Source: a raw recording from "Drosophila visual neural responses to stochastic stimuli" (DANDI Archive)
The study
The authors changed ion channel expression in single cell types of the fruit fly motion-detection circuit, to ask how input timing sets the speed tuning of motion detection. T4 (light edges) and T5 (dark edges) are direction-selective; Mi1 is an excitatory input to T4.

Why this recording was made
It is one of many. By its label it is a genetic control, a female with the Mi1 driver but no manipulation, for comparison with altered flies. Two-photon imaging (930 nm) of the optic lobe of a living fly; T4 and T5 carry GCaMP6f, brighter when calcium rises. Left: fluorescence. Right: dF/F against each pixel's 25th percentile in this clip, linear from -100% (black) to +600.5% (white), dim pixels damped. The clip is 0 to 59.69 s of a longer session, 4 raw frames averaged per frame (about 0.31 s), assuming 13 Hz; the series header says 3 Hz, taken to be an error. The session included isolated bars, but stimulus type and times in this clip are not stored. Stored frames appear motion-corrected; 144 raw frames were moved back, so black margins and jumps may be artefacts. Horizontal stripes or uniform flicker are probably stray stimulus light. Scale not recorded; the view may be rotated or mirrored.
Question for this clip: does T4/T5 fluorescence change during the minute, and if so where and when? It was not selected for any event.

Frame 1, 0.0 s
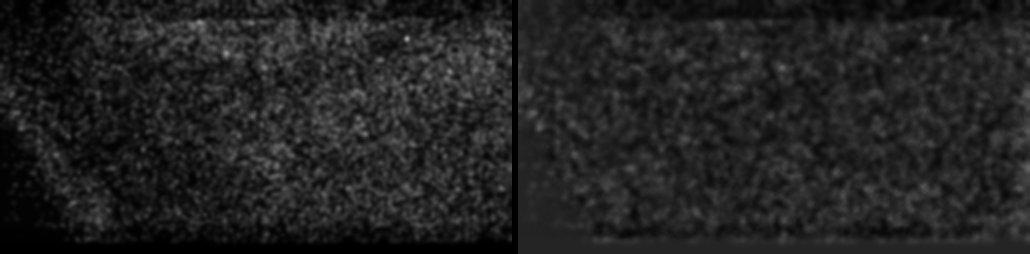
T4 and T5 neurons are at or near resting calcium here, with no group of terminals standing out as active. Their GCaMP6f gives a dim, diffuse glow through a broad neuropil, bounded on one flank by a faint oblique band that may be its margin or a separate layer. The dF/F map stays close to baseline throughout, and its fine grain, like that in the close-up, is what sparse photon counts would give, so I would not read single specks as active axons.

In the fly, T4 dendrites in the medulla compare inputs from neighbouring points in visual space. Mi1 supplies fast excitation when light increases, while other inputs arrive with different delays or inhibit, so T4 responds best to light edges moving one way. T5 does the equivalent for dark edges in the lobula. Both send axons to four lobula plate layers, one per preferred direction; this field is probably lobula plate, but no layers can be assigned.

The study asks whether changing channels in a cell such as Mi1 shifts input timing and thus speed tuning. This control fly carries the driver alone, so Mi1 should be normal. A stimulus response should appear as a local, transient calcium rise in retinotopically matched terminals.

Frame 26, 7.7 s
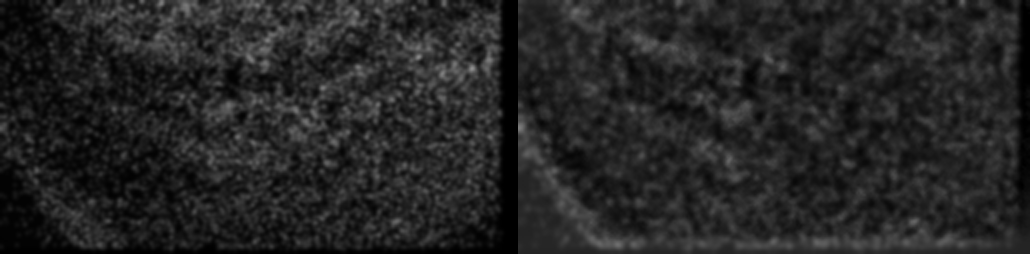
A small group of T4/T5 processes has a clear calcium rise early in this interval, then returns to rest. One compact patch brightens at 0.6 s, peaks at 0.9 s and stays strong through 1.8 s. A second, smaller patch across a dark curved gap joins at 0.9 s and is much weaker by 2.2 s. The larger patch keeps a shrinking core until about 3.1 s and is close to rest by 4 s. It holds the same tissue site in displaced and steady frames alike, so calcium entry explains it better than tissue moving into focus. GCaMP6f clears within about a second in other neurons, so a response this long probably reflects input that continued beyond the peak.

The rest of the neuropil stays near baseline, as expected if input reached only a few retinotopic columns. The curved bands now visible suggest stacked layers, and the two patches may be one visual location represented in two of them, though layer identity is unknown. From about 4 to 7.7 s no site stays raised, and the brighter oblique margin at 7.7 s probably reflects displacement.

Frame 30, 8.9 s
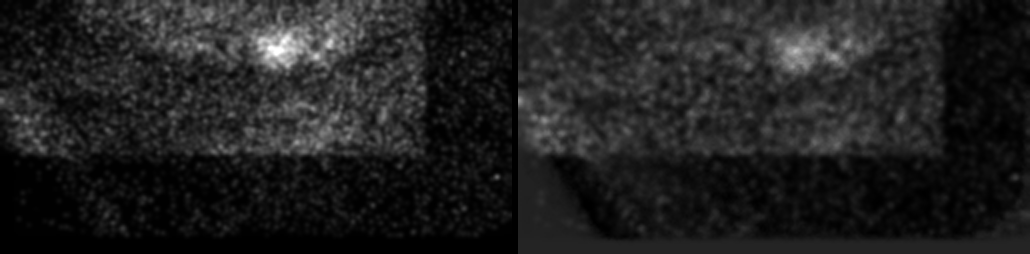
A compact group of T4/T5 processes has a clear calcium rise within one curved band of the neuropil. The band is visible but has no bright focus at 8.0 s. By 8.3 s an irregular patch stands several-fold above baseline, and at 8.6 s its core is at least as bright and more compact. Because the layer was already in view and the patch appeared before the large field shift at 8.9 s, calcium entry explains it better than tissue moving into focus.

The patch stops sharply at the dark gap, and the facing band gains only a faint, broad glow. Strong activity in one band fits terminals of one preferred direction at one retinotopic location, so a local moving edge is a plausible trigger, though T4 and T5 cannot be separated here.

By 8.9 s the signal reaches further along the band. The core has not lost calcium: its fluorescence is about the same as at 8.6 s, while tissue just beside it, faintly raised at 8.6 s, has roughly doubled its rise. Neighbouring terminals are therefore joining in, although averaging displaced frames adds some smear.

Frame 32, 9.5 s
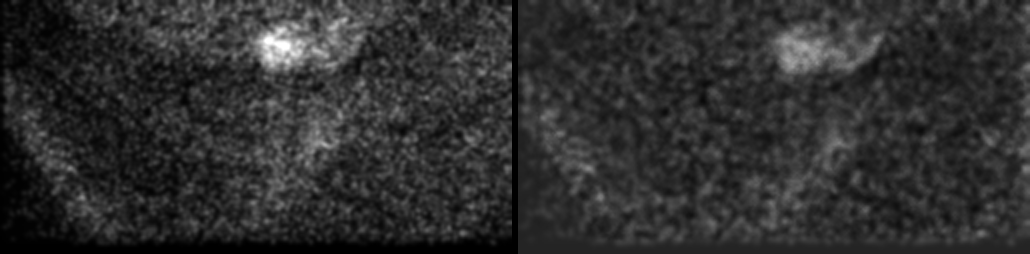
The active T4/T5 terminals still hold high calcium, and the response now includes more than one site. At 9.2 s the core is compact and at its brightest so far. Beside it, across a narrow dark gap, a thin oblique strip is now resolved as a separate bright process, and a fainter focus appears across the dark zone in the facing band. The end of the oblique margin nearest the curved bands has brightened too, in tissue that was in view and dim at 8.6 s.

The separate strip suggests that a second group of terminals has been recruited, as would happen if an edge moved on to neighbouring columns, though it could equally be responding to the same stimulus. The weaker distant focus may be terminals in another layer sharing that visual location, or connecting axons. The margin may hold processes serving another visual location.

By 9.5 s the core is a little dimmer but still well above baseline, the strip merges into a broad arc, and the distant focus is faint. Calcium clearance may have begun, but blurring from displaced frames could produce the same change.

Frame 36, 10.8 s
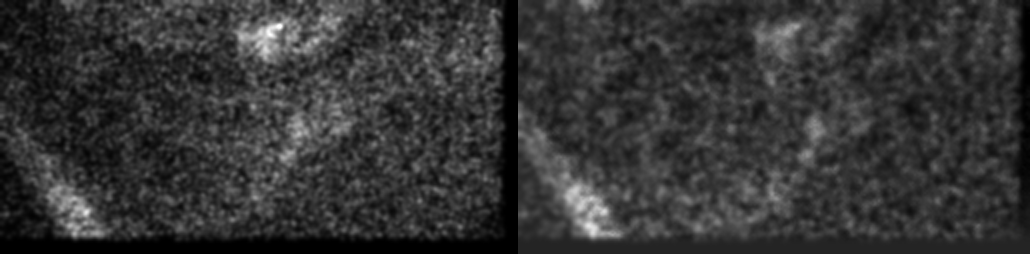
The first group of T4/T5 terminals is now losing its calcium, while activity passes along the oblique margin. At 9.8 s the core, its neighbouring strips and the thin process across the dark zone are all sharp and bright again, so the dimming at 9.5 s was mostly blur. The core then loses about 40% of its rise by 10.5 s and holds there at 10.8 s. That partial, uneven fall suggests that input is tailing off rather than stopping at once. The strips and distant process fade too, consistent with a shared stimulus.

The end of the margin nearest the curved bands, raised at 9.2 s, has faded by 9.8 s, while raised calcium appears progressively further along and is strongest at the far end by 10.8 s. This order survives allowance for field shifts, so successive groups of terminals or other T4/T5 processes are probably being recruited, as an edge crossing neighbouring visual locations would do.

A uniform haze also begins to rise, by a similar amount in the layers and in dim tissue between them. Calcium would follow the labelled processes, so this is probably stray light from a brightening display; it inflates dF/F in dim tissue.

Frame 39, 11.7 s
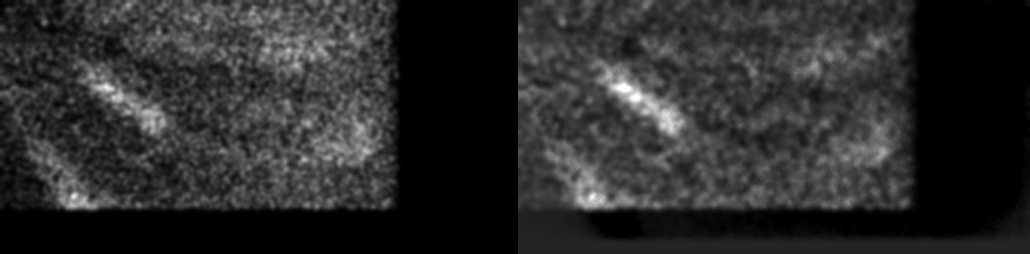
A second set of T4/T5 processes is now strongly active, while the first declines toward rest. Calcium at the far end of the oblique margin roughly doubles from 10.8 to 11.4 s, with the field fairly steady, so calcium entry explains this rise better than tissue moving into focus. Over the same time the first core falls to about a quarter of its peak rise, though it is not yet at baseline.

At 11.4 s a separate compact focus lights up across a dark gap from the margin, where only a faint trace was visible at 11.1 s. By 11.7 s raised calcium extends from that site along a strip running roughly parallel to the margin, with the starting point already dimmer and the stretch toward the neuropil's centre now bright. Successive neighbouring terminals were probably recruited, as an edge moving across retinotopic columns would do, although motion blur could lengthen the strip.

The margin's apparent dimming at 11.7 s is not evidence of calcium clearance: the field has jumped, probably pushing its brightest segment out of view. The uniform haze keeps rising, which fits a display that is still brightening.

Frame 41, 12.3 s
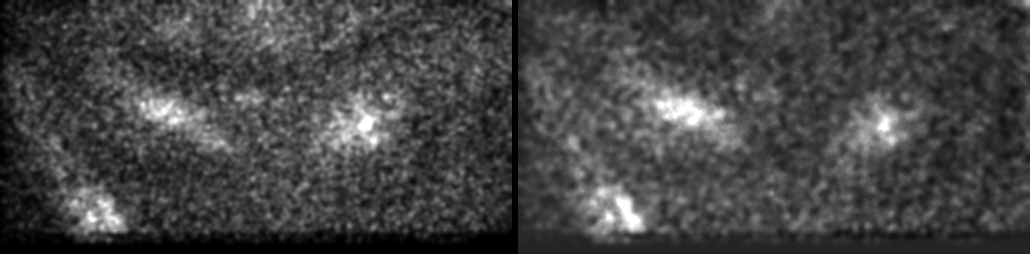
Three separate sets of T4/T5 processes now hold raised calcium together, so activity has spread beyond the margin and the strip facing it. In that strip, the peak at 12.0 s has moved further toward the centre of the neuropil, into a compact, very bright focus, leaving a weak tail where the response began. The peak moves further than the margin does, so field displacement alone does not explain it. A moving edge exciting successive terminals probably could. By 12.3 s the focus is broader, because the leading part of the strip is still gaining calcium while the trailing part loses it.

Across the neuropil, a faint glow at 11.7 s becomes a clear patch by 12.0 s and a compact core by 12.3 s, in both raw fluorescence and dF/F. This patch lies across the dark gap from the first group's layer, so it is a different site. It may overlap the thin process that was weakly active with that group.

The margin is bright again as the field recovers, supporting displacement as the cause of its apparent dimming.

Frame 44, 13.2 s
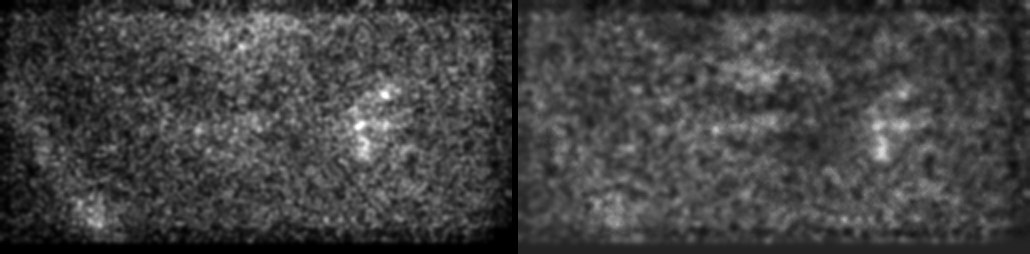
The three active sets of T4/T5 processes are losing calcium, roughly in the order they gained it. The margin is already weaker at 12.6 s, just as the strip and the distant patch become sharp and strong. By 12.9 s the strip has faded too, while the patch keeps a very bright core. Because that core is still crisp, blur alone does not explain the strip's decline; input there has probably ended and calcium is being cleared, though a focus shift could contribute.

Before fading, the strip's strongest calcium reached its inner end at 12.6 s, beyond the focus of 12.3 s, while its outer end was almost back to rest. Activity has therefore crossed the strip in about 1.2 s, in one direction, as a moving edge would cause. The patch also resolves into a core with a short row of beads, possibly separate axon varicosities, and a weaker streak appears in the curved band across the gap at 12.9 s.

At 13.2 s only broken remnants remain. The patch's fragments and the horizontal smears suggest mixed displaced frames, so this last drop is probably exaggerated.

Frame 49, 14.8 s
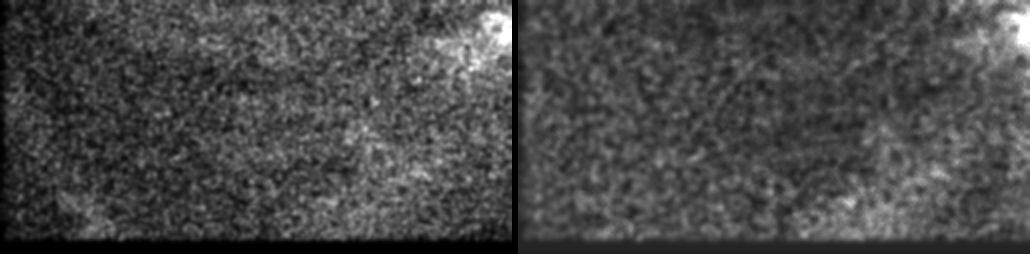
The far patch of T4/T5 terminals finishes its response here, and two further groups become active. At 13.5 s the patch's core and a small focus near the margin are crisp and bright again, confirming that blur exaggerated the drop at 13.2 s. By 14.2 s only a small core remains, although the neuropil's bands are sharp, and by 14.5 s it is faint. This fade over about 1 s again fits calcium clearance after input ends.

A new site at the field edge is absent at 14.2 s, very bright at 14.5 s, and larger at 14.8 s, in both fluorescence and dF/F. Calcium entry in terminals serving another visual location is likely, but the field edge cuts the site off, so active tissue could also have moved into view, and blur may add to its spread.

A broad oblique band on the far side of the neuropil also gains calcium. It is barely raised at 13.5 s, distinct at 14.2 s and strongest at 14.5 to 14.8 s. It keeps its place in the tissue through several field shifts and stands above the uniform haze, so a weaker, more extended response is likely.

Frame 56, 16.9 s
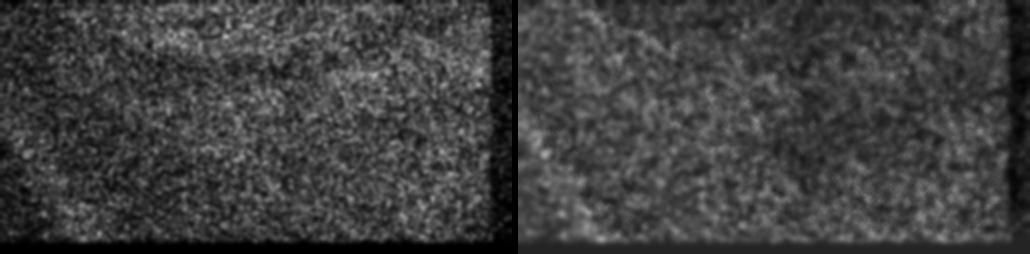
The T4/T5 terminals at the field edge finish a short response here, and the neuropil then settles near resting calcium. At 15.1 s the site comes further into view and resolves into two or more very bright, compact foci, in both fluorescence and dF/F. These could be neighbouring varicosities or terminals, and they suggest that part of the spread at 14.8 s was blur.

At 15.4 s only a sliver remains at the border, but the field has shifted, so some of that drop may be active tissue leaving view. By 15.7 s the layers are back near their 15.1 s position and only a weak trace remains, and by 16.3 s there is none. Calcium has therefore probably been cleared within about 1 s, as GCaMP6f allows. The broad oblique band fades over the same time and is nearly gone by 16 s, so the two sites may share the end of one stimulus.

No new group is recruited through 16.9 s, so local input has probably paused. The uniform haze has stopped rising and stays high, which raises dF/F everywhere; if it is display light, terminals fall quiet once brightness stops changing, as motion detectors should.

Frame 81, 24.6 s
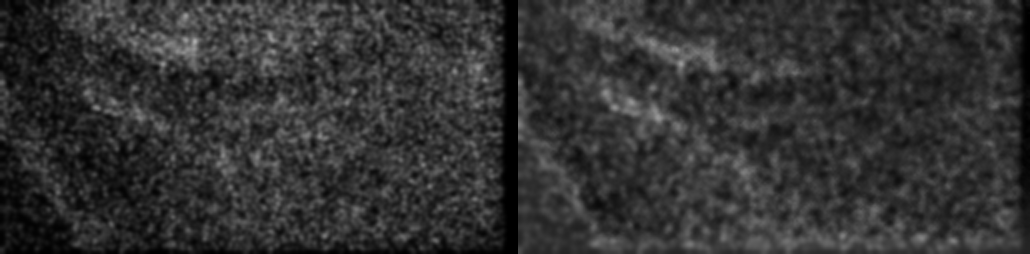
T4/T5 terminals stay near resting calcium through 23.1 s, then a paired response appears in two facing layers and travels along them. The lone specks at 19.4 and 20.9 s do not recur and are probably noise, while dF/F glints at the field border probably come from the moving margin.

At 23.4 s two compact foci are bright in both fluorescence and dF/F, one at the field edge and one across a dark gap, and both strengthen at 23.7 s. From 24.0 s they lengthen into streaks along the curved bands. By 24.6 s the starting points are weak and the strongest calcium lies further into the neuropil in both bands, an order that survives allowance for field shifts. Neighbouring terminals were probably recruited as the first cleared calcium, as a moving edge would do. Their matched positions strengthen the idea that one visual location is represented in two layers.

The uniform haze begins to fall from about 21.5 s and has lost about half its height by 24.6 s, so the display was probably dimming. T5 cells respond to moving brightness decrements (PMC5582866), so T5 is a plausible source, though T4 cannot be excluded.

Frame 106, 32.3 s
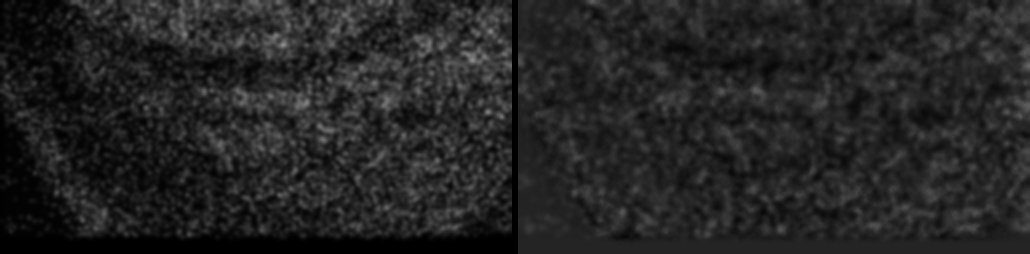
The T4/T5 response keeps travelling along one curved band before the neuropil settles. From 24.9 s raised calcium leaves the paired streaks and reaches the middle of the band nearer the field border. It is brightest at 25.5 s, at a little over half the strength of the strongest earlier site, then moves further along, with a separate small focus beyond it at 26.2 to 26.5 s. The facing layer gains little by then. By 27.1 s all of this is near rest. The band stayed in view, so passage of an edge across successive columns, followed by calcium removal, explains the sequence better than displacement.

From 28.0 to 29.2 s the far end of the oblique margin is weakly but steadily raised, with a faint arc across the neuropil, and both fade by about 30 s. This is probably minor activity, since it holds its place over several steady frames.

The uniform haze has gone by about 27.5 s, so this response falls within its decline. By 32.3 s the curved bands are distinct in raw fluorescence yet near baseline in dF/F, so they show resting indicator in the layers, not activity. Local drive has probably paused.

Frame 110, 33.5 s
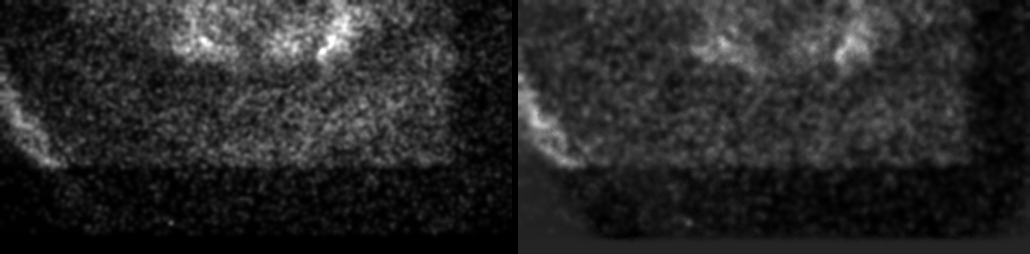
T4/T5 terminals leave rest again here, with at least two sites in the neuropil and part of the oblique margin gaining calcium almost together. Through 32.9 s the layers stay near baseline apart from weak, isolated spots, while the uniform haze begins to rise from about 32.6 s, so the display was probably brightening again. One irregular patch is raised at 33.2 s. By 33.5 s it is stronger, a second, very bright patch has joined it, with a weaker glow between, and the margin has also strengthened in both signals. Only the margin's end nearest the curved bands is in view.

The field jumps between 32.9 and 33.2 s, so the first patch and the margin's initial brightening could partly reflect a focus change. But the field borders barely move between 33.2 and 33.5 s, so calcium entry better explains the second patch and the margin's further rise. Allowing for the jump, both patches fall on mid-neuropil tissue that was already in view and quiet.

The second patch lighting about 0.3 s after the first fits successive retinotopic columns, probably driven by a moving edge. The near-simultaneous rise at the margin could instead reflect a wider stimulus.

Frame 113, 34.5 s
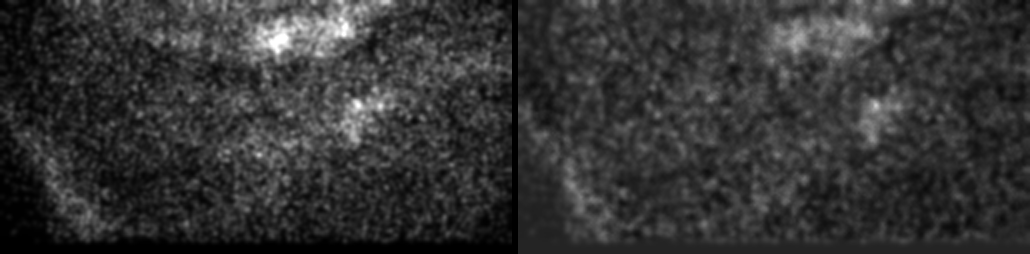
The response reaches its peak here, then T4/T5 terminals begin to lose calcium while a facing layer stays active. At 33.8 s the second patch and the glow beside it are very bright in both signals, and a compact patch appears across the dark gap, in tissue already in view and only faintly raised at 33.5 s. This again fits one visual location represented in two layers. A faint thread runs from the bright patch toward the facing layer, possibly an axon, but it is seen only once.

The first patch fades as the tissue between the two fills in, forming a broad band by 34.2 s. That order weakens my earlier reading of a simple column-by-column sweep: a wider or more complex stimulus is also plausible.

By 34.5 s the band is weaker in dF/F, while the facing patch is compact again after blurring. The margin, declining since 33.5 s, stays weak even with more of it in view, so calcium is probably being cleared there, although a focus change could contribute.

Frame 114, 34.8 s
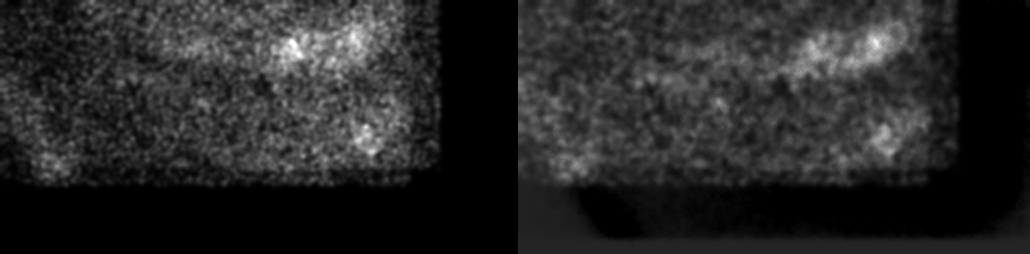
T4/T5 terminals in both facing layers still hold raised calcium, so the response is outlasting its peak rather than ending abruptly. The band keeps two foci and the patch across the dark gap stays compact, in both fluorescence and dF/F. In raw fluorescence the band's main focus is weaker than at 34.5 s, which fits calcium removal continuing after the drive declines, although a focus change could dim it too.

In dF/F the strongest point has moved to the band's outer end. That could mean activity passing to neighbouring terminals, as a moving edge would cause. But this end was already bright in fluorescence at 34.5 s, and both it and the facing patch have shifted together by a modest amount. Tissue displaced onto pixels with a lower baseline would look the same, so I would not count it as recruitment.

The oblique margin is reduced to a small weak patch, but most of it is now cut off by the displaced field, so its calcium cannot be judged.

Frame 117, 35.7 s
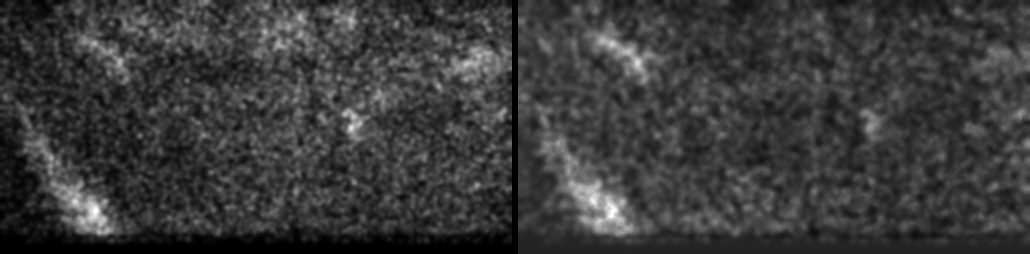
T4/T5 activity shifts between sites here: the mid-neuropil band and its facing layer wind down while processes nearer the oblique margin hold raised calcium. At 35.1 s a thin strip facing the margin turns bright in both signals. Its tissue was in view and only slightly raised at 34.8 s, so calcium entry is likely, although blur could have hidden a faint strip. It peaks at 35.4 s and is weaker by 35.7 s. It lies beside, rather than on, the strip active near 11.7 s, so it is probably a neighbouring group of terminals, perhaps in the next layer.

The band's foci are still crisp in fluorescence at 35.1 s although their dF/F has dropped, supporting the view that displacement alters dF/F there. By 35.7 s the band is near baseline and only a small facing focus persists, consistent with calcium clearance.

Raised calcium also passes along the margin. Its middle brightens from 34.8 to 35.4 s, after the end nearest the curved bands had faded, and its far end is strong in both signals at 35.7 s. That end had been cut off, so its onset cannot be timed, but the order fits a moving edge. The patch at the far field edge barely rises in dF/F and is probably mostly resting indicator.

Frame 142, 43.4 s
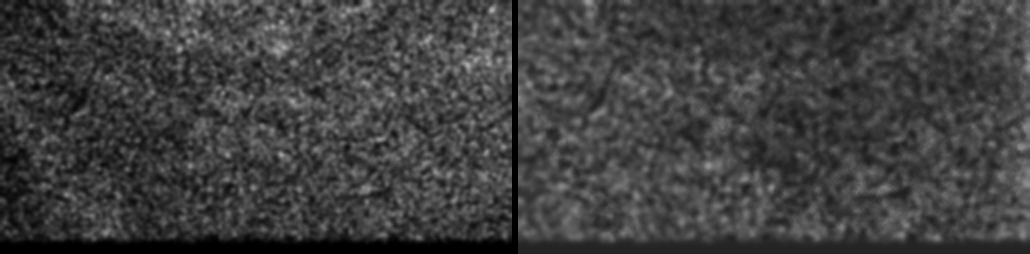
The T4/T5 processes clear the calcium from the last response, and a weaker paired response follows before the neuropil returns to rest. By 36.3 s the strip and the small facing focus are gone, while the margin fades stepwise from 35.7 s and is barely distinct by 37.5 s. It stays in nearly the same position, so calcium removal after input ended explains the loss better than displacement. The margin probably outlasts the strip because it was driven later.

From 37.5 to 39.4 s two sites facing each other across the dark gap are raised together: the mid-neuropil core and a short stretch of the opposite band. At about a third of the core's rise at 34.5 s they are weak, but they hold their places in the tissue over several frames and stand above the haze, so low terminal activity is likelier than displaced resting indicator. Such a pair again fits one visual location represented in two layers.

The uniform haze levels off by about 38 s. No strong site appears from 40 to 43.4 s, so local drive has probably paused again once brightness, if that is what the haze reports, stopped changing.

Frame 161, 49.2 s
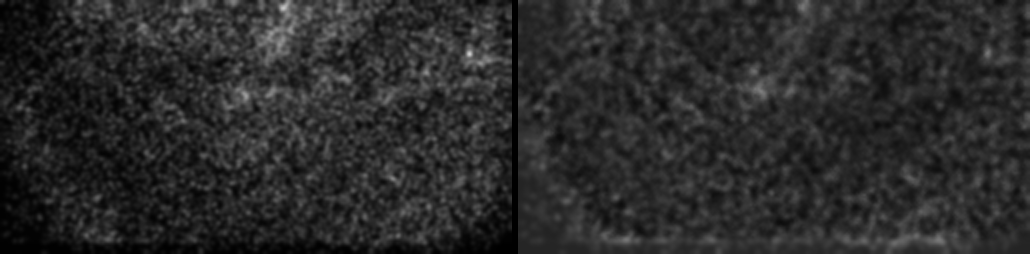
T4/T5 terminals stay near resting calcium until about 46.5 s, then a weak but real response spreads through facing layers. From 43.4 to 46.2 s no focus persists. The layers are hard to distinguish then because the uniform haze is still high; it falls from about 44.5 s, so the display was probably dimming.

From 47.1 to 47.7 s one side of the curved band is modestly raised. By 48.0 s the mid-neuropil core has joined it, with a compact focus facing it across the gap, and both are strongest at 48.0 to 48.6 s and weaker by 49.2 s. They keep their places in the tissue over several frames, so calcium entry explains them better than indicator-rich tissue coming into focus. The core reaches only about 40% of its strongest rise. The pair falls on nearly the same two sites as the weak pair near 38 s, which supports a shared visual location in two layers, and a faint or poorly oriented edge could drive both.

The small spot near the field edge at 49.2 s barely rises in dF/F, so I would not call it active.

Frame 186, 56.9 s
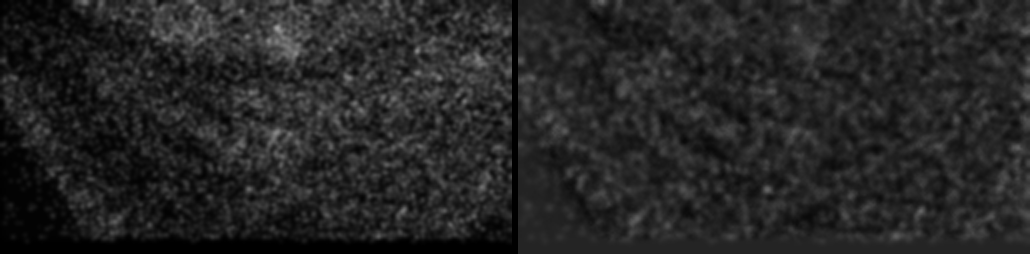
T4/T5 terminals return to near resting calcium, with no strong response in the interval. The weak pair fades to a trace at 49.5 s and is gone by 50.5 s, as expected if calcium is removed after a brief, weak input. The uniform haze reaches its floor at about the same time, so the response again ended with the change in light.

The curved layers and oblique margin are distinct in fluorescence at 51.7 and 54.5 s, yet dF/F barely rises along them. This shows resting indicator outlining the processes. Deeper in the neuropil, a small site is slightly raised from about 51.4 to 52.6 s, as a spot and then as a thin process, and is back at baseline by 54 s. It is faint but recurs at one place, so it is more likely brief activity in a few processes than noise.

At 56.9 s a patch in the layer across the gap is brighter in fluorescence but hardly rises in dF/F. It could be indicator-rich tissue in focus or the very start of a calcium rise. Otherwise local drive has paused.

